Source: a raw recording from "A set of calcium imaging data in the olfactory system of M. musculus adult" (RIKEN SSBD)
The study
In vivo two-photon GCaMP imaging at several levels of the mouse olfactory system, comparing activity during nasal airflow (natural breathing, artificial sniffing or continuous flow) and during odors at several dilutions.

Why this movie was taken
It is one trial of a concentration series with mixtures containing acetophenone or guaiacol, in a tracheotomized mouse. This is the blank, no-odor trial (inferred from the file name). The signal is GCaMP3, said to be in mitral/tufted cells of the olfactory bulb (dendrites in glomeruli, inferred). Artificial sniffing is about one cycle per 0.6 s (inferred). Both panels show the same 509 x 24 µm strip, 0.66 µm per pixel, enlarged 3x. Top: fluorescence in gray, fixed contrast, lightly smoothed. Bottom: dF/F against the 48-53 s mean, blurred 4 µm: black no change, red to yellow to white increases, blue to cyan decreases. 207 frames, 0.106 s apart, each the mean of 3 scans, cover 48.0-69.8 s of a 73 s recording. Stimulus and sniff times are not recorded; odor onset in the odor trials is inferred at about 55 s. There is no motion or bleaching correction, and detector offset is not subtracted. The narrow strip shows only part of the field.

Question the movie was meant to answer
Does fluorescence in this strip change over time during artificial sniffing without odor, and if so when and where?

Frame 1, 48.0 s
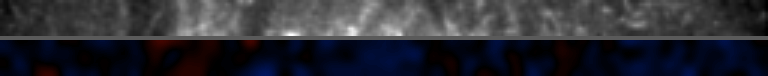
This strip crosses the glomerular layer of a mouse olfactory bulb, where GCaMP3 probably fills the dendrites of mitral and tufted cells. In each glomerulus, axons of olfactory sensory neurons sharing one receptor release glutamate onto the apical tufts of these cells, while periglomerular and short-axon cells supply inhibition. Calcium entering the tufts through glutamate receptors and voltage-gated channels brightens GCaMP3, which follows spiking only slowly, over hundreds of milliseconds.

Tracheotomy separates breathing from nasal airflow, so the experimenter sets the sniff. From other work, airflow alone can excite sensory neurons, partly because many are mechanosensitive, and can pace mitral/tufted cells. This blank trial asks how much activity sniffing evokes without added odor, the background against which the mixture responses must be judged.

At 48.0 s the dendrites appear near their resting calcium level. The neuropil is brightest through the middle of the strip, with fine process-like texture and darker gaps that may be vessels or borders between glomeruli; resting brightness reflects indicator content and depth as well as calcium. The dF/F is weak, slightly below baseline in most places with a few small patches above it. That could be a low point in the sniff cycle or noise, which one frame cannot separate.

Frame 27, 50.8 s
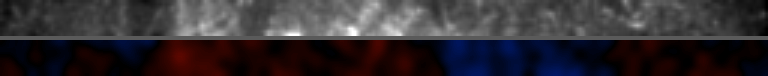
Neighbouring glomeruli are probably following the sniff at opposite phases, even without added odor. Dendrites in the middle of the strip rise and fall about every 0.6 s, peaking near 48.4, 49.0, 49.6, 50.2 and 50.9 s. Those on the far side of a dark gap do nearly the opposite, peaking near 48.7, 49.4, 49.9 and 50.6 s and falling whenever the middle rises. The swing is weak, within about 10% of resting fluorescence either way, and the end beyond the middle group barely takes part.

The sign flips sharply at that gap while the dendritic texture stays in place, which suggests glomerular borders rather than tissue movement, though focus shifts remain possible. The wider territory probably spans more than one glomerulus. The period matches the inferred sniff. In other work, olfactory bulb inputs lock to the sniff without added odor, and mitral and tufted cells prefer different phases (PMC7378796). Receptor sensitivity, airflow timing and local inhibition could set the phase of each glomerulus. The changes are reversible, with no sustained rise.

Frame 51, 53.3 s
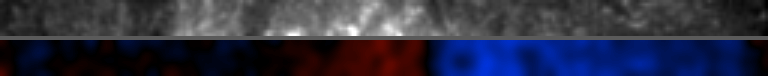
The glomeruli keep alternating once per 0.6 s cycle, while calcium in the far territory also begins to sink beneath that rhythm. Middle dendrites next to the dark gap are high near 50.8, 51.4, 52.0, 52.7 and 53.3 s and low between. Dendrites across the gap stay nearly opposite: they rise at 51.2, 51.7 and 52.3 s and dip at 51.5, 52.1 and 52.7 s.

From about 52.6 s each far peak reaches only baseline and each trough goes deeper, so at 53.3 s the whole far territory sits at its lowest calcium so far, about 14% below rest in its inner part. The swing itself stays about as large, so the rhythm has not failed; its mean level has dropped by roughly 5%. Reduced spontaneous input or stronger inhibition could lower the mean this slowly, and a slow focus drift could too.

The middle probably contains more than one glomerulus: at 53.3 s only the part nearest the gap is clearly raised, while the part beyond a second dark band stays near baseline.

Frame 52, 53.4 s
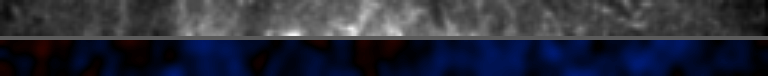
The far territory starts its next rise, regaining more than half of its lost signal within one frame, about 0.1 s, while the middle dendrites fall from above baseline to near or below it. The contrast across the dark gap almost vanishes because the two groups are crossing between opposite extremes, leaving nearly the whole strip weakly low.

This is an ordinary turn of the 0.6 s rhythm: earlier cycles changed as much between neighbouring frames, for example near 49.2 s. Fresh sniff-driven input probably lifts the far tufts while calcium clears in the middle. The far processes stand out better as they brighten, which rising calcium against dim surroundings would do as well as refocusing.

Tissue movement cannot be excluded, but other trials of this strip make it an unlikely main cause. After a guaiacol mixture (1:100), the inner far glomerulus loses its rhythm almost completely while its outer neighbour in the same focal plane keeps cycling. The low mean level at this point of the trial is a separate, slower change. No sustained response has appeared.

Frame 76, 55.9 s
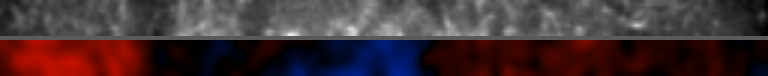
Activity now changes across much of the strip within one or two sniffs of the inferred 55 s odor onset. The far territory moves first: both its inner and outer parts surge together at 55.2-55.4 s to about 15% above rest, their highest calcium so far, and fall back by 55.6 s. The middle group farthest from the gap then makes its own strongest rise at 55.6 s, keeping its opposite phase.

The dendrites at the near end, which had barely followed the sniff, rise faintly at 55.4-55.6 s and then abruptly from 55.8 s, reaching about 17% by 55.9 s. They brighten as one block nearly 100 µm long that stops at a border, about the scale of a glomerulus, so its tufts probably received a burst of sensory input.

This sequence starts when responses begin in the odor trials of this strip, which suggests something linked to stimulus delivery. A flow or pressure change at valve switching could strengthen one sniff everywhere, while solvent or residual odor could excite the near glomerulus selectively; spontaneous activity is less likely but possible.

Before this, the usual alternation continued from 53.4 s, with the far mean recovering only around 55 s.

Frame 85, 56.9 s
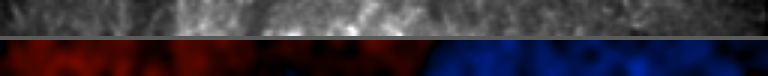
The glomerulus at the near end stays active across more than one sniff, so its response is more than a single burst. Its tufts are strongly raised at 55.9-56.0 s, weaken by 56.3 s, recover at 56.6 s to about 18% above rest, their strongest signal so far, and weaken again by 56.9 s without returning to baseline. Probably each sniff renews sensory input before calcium has cleared. The cause, in a blank trial, remains unknown.

The dips at 56.3 and 56.9 s are one 0.6 s cycle apart and coincide with the far territory turning low and the middle turning high, so this glomerulus now cycles more strongly, close to the far territory's phase. The drop after 56.6 s loses about half the signal in 0.3 s, which lies within published GCaMP3 decay rates of 1-5 per second (PMC4630588), so calcium clearing between sniffs can explain it without movement.

The surge in the far territory has ended, and both it and the middle group are back to alternating around their usual levels.

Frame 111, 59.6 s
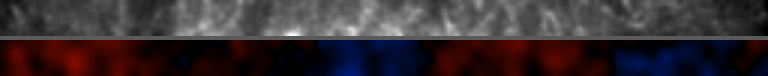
The near-end glomerulus is coming down from its response, still one step per sniff. Its tufts peak near 57.1, 57.7, 58.4, 58.9 and 59.5 s and dip between, with peaks falling from about 15 to 8% above rest and dips from about 7 to 3%. The response therefore wanes over roughly 3 s while sniff-timed signal persists. Sensory input probably declined through adaptation, fading stimulus or growing local inhibition; the frames cannot separate these.

The middle and far groups still alternate, but the far territory now divides. Its outer part oscillates around a mean lowered by about 4%, while its inner part stays around rest. Outer tufts therefore barely reach baseline at 57.7 s, when inner tufts are high. The border between them lies where odor trials of this strip also show a boundary, which supports two glomeruli.

The outer glomerulus is also depressed during acetophenone-mixture trials, so inhibition from more active neighbours may lower it here. The drop is small, and the far territory sank by a similar amount before 55 s without an obvious trigger, so spontaneous drift remains possible.

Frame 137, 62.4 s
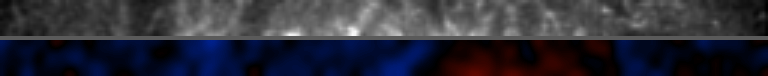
The near-end glomerulus finishes its response, and its tufts return to resting calcium. Small sniff-timed peaks remain near 60.2, 60.7 and 61.4 s, about 4-6% above rest, and then the tufts sit near or slightly below baseline from 61.7 s. The episode therefore lasted about 6 s. GCaMP3 decay alone is too fast for such a tail, so weak sensory input probably persisted before ending.

The outer far glomerulus recovers at almost the same time. It is deeply low at 60.4 and 61.0 s, then at 61.2-61.3 s rises above baseline and goes on cycling around rest. A raised near glomerulus and a lowered outer far glomerulus thus end together, close to when responses begin to fall in most odor trials of this strip. That coincidence favours a cause tied to stimulus delivery, such as altered flow or traces of odor, over spontaneous activity, though one trial cannot settle it.

The middle and inner far dendrites keep alternating around nearly steady levels. At 62.4 s the inner far part is already rising while the outer part follows within about 0.1 s, so this split is a small lag and not the earlier sustained difference.

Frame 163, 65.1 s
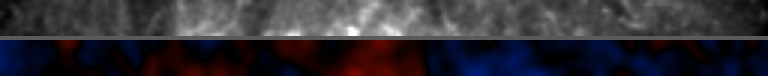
The near-end glomerulus stays at rest, so its roughly 6 s response has ended. From 62.4 to 65.1 s its tufts remain near or slightly below baseline, with only a weak 0.6 s ripple. The middle group's mean is slightly low too, so bleaching or a general drop in input could explain the deficit better than inhibition of one glomerulus.

Elsewhere the alternation continues with unchanged strength. The middle is high at 62.8, 63.4, 64.0, 64.6 and 65.1 s and low between, opposite to the far territory, so the same phases have survived the whole near-end episode. Far processes stand out when that territory is bright and fade when it is dim, but they stay in place and keep their pattern, as expected if calcium in them rises and falls.

Breathing through the trachea could still move the tissue at a similar period and add to the swing. The inner far part leads the outer part by a few hundredths of a second, so at 62.4 and 64.2 s it alone is raised and the outer part follows by the next frame or two. Two glomeruli with slightly different sniff timing would do this.

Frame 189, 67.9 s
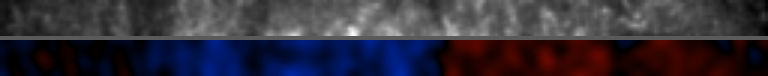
The near-end glomerulus remains at rest, with no second response, so its 6 s episode still looks like a single event. Its tufts stay near or slightly below baseline.

The middle tufts keep swinging once per sniff, high near 65.1, 65.8, 66.9 and 67.6 s and low between, with a weaker peak near 66.4 s. Their low at 66.1 s is the deepest so far because their mean level has also sunk a little, most on the side away from the gap; bleaching, reduced input or focus drift could lower it. The far territory does the opposite throughout and its own mean hardly changes.

The rhythm keeps its timing: 67.5 s shows almost no contrast only because the two groups are crossing, and the middle is high again at 67.6 s. At 66.1 s the inner far part has risen and the outer part follows a frame later, the same small lag as before, whereas both are already high at 67.9 s. Such stable timing across more than 30 cycles fits pacing by a steady external rhythm such as the artificial sniff.

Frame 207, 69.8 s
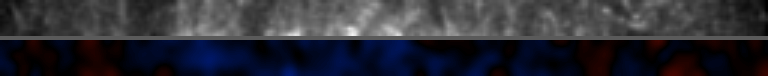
The middle and far territories swap levels about every 0.3 s to the end of the record. The middle is low and the far territory high at 67.9, 68.5 and 69.1 s, with the reverse at 68.2, 68.8 and 69.4 s. At 69.5 s the middle is falling and at 69.8 s the groups are crossing, so the small contrast there is a phase of the cycle and not a weakening.

The swings are only about 10% of resting fluorescence, and calcium clearing between sniffs is probably fast enough for GCaMP3 to follow them. Sniff-driven calcium therefore seems the likelier main cause, with breathing movement possibly added. The far territory is raised as a whole at 68.5 and 69.1 s because its two glomeruli peak almost together, the outer one slightly later.

In the middle, only the part beside the gap stays raised at 69.5 s, as at 53.3 s, so its groups also differ slightly in timing.

The near-end glomerulus shows only its small ripple. Its 6 s episode after 55.4 s, partly shadowed by the lowered outer far glomerulus, remains the clearest sustained response in this blank trial, with its cause still unresolved.

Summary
In each glomerulus, olfactory sensory neurons sharing one receptor excite the apical tufts of mitral and tufted cells, and local interneurons restrain them. Calcium entering the tufts brightens GCaMP3. Airflow alone can drive this input, so a blank trial shows the background beneath odor responses.

From 48.0 s to the end, the middle and far territories alternated in nearly every 0.6 s cycle, each swinging by about 10% or less across a sharp border. The timing and strength hardly changed, while the mean level of the far territory sank for about 2 s before 55 s.

Near the inferred odor onset, both far glomeruli surged at 55.2-55.4 s and the middle part farthest from the gap at 55.6 s. One block at the near end, about 100 µm long and probably a single glomerulus, then rose strongly from 55.8 s, peaked near 56.6 s at about 18%, waned sniff by sniff and reached rest by 61.7 s. The outer far glomerulus stayed slightly low from about 57 s until 61.2 s. Neither change recurred clearly.

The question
Yes, fluorescence changes without odor, in two ways. First, a steady 0.6 s rhythm runs through the middle and far glomeruli at opposite phases, with only a weak ripple at the near end. It matches the inferred sniff, and calcium is its likelier main source: in a guaiacol trial of the same strip the rhythm almost disappears from the inner far glomerulus while its neighbour keeps cycling, which shared tissue movement would not readily do. Sniff and breathing times are unrecorded, so some movement may add to it. Second, changes cluster between about 55.2 and 61.5 s: a brief far surge, the near-end response and a small outer far depression. These times match the odor window of other trials, so valve, flow, solvent or residual-odor effects are more likely than spontaneous activity. A single strip and blank trial cannot separate them.

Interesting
1. One glomerulus responded for about 6 s in a blank, ending as an outer far glomerulus recovered. Residual acetophenone mixture could contribute, because it excites the near block and depresses the outer far one in other trials. However, the inner far glomerulus, strongly excited by that mixture, showed no sustained rise. I am fairly confident that calcium rose, but not of the cause. Repeating blanks with the valve silent, switched to clean air or moved in time, while recording flow, would test this.

2. That response waned over several seconds with a sniff rhythm on top. Sensory adaptation, growing inhibition or a fading stimulus could explain it, with moderate confidence that input is renewed each sniff. In other work, weaker glomerular responses after a 30 s odor were attributed to adaptation of sensory neurons (PMC4585128). Imaging sensory axon terminals in the same glomerulus would show whether input itself declines.

3. Neighbouring glomeruli cycle half a cycle apart without odor. Sniff-locked mitral and tufted activity at different phases is known from other work (PMC7378796), so this may be a resting phase pattern that odor then shifts. I am fairly confident that calcium contributes most. Trials with nasal airflow stopped while breathing continues, or a calcium-insensitive red marker, would test how much movement remains.

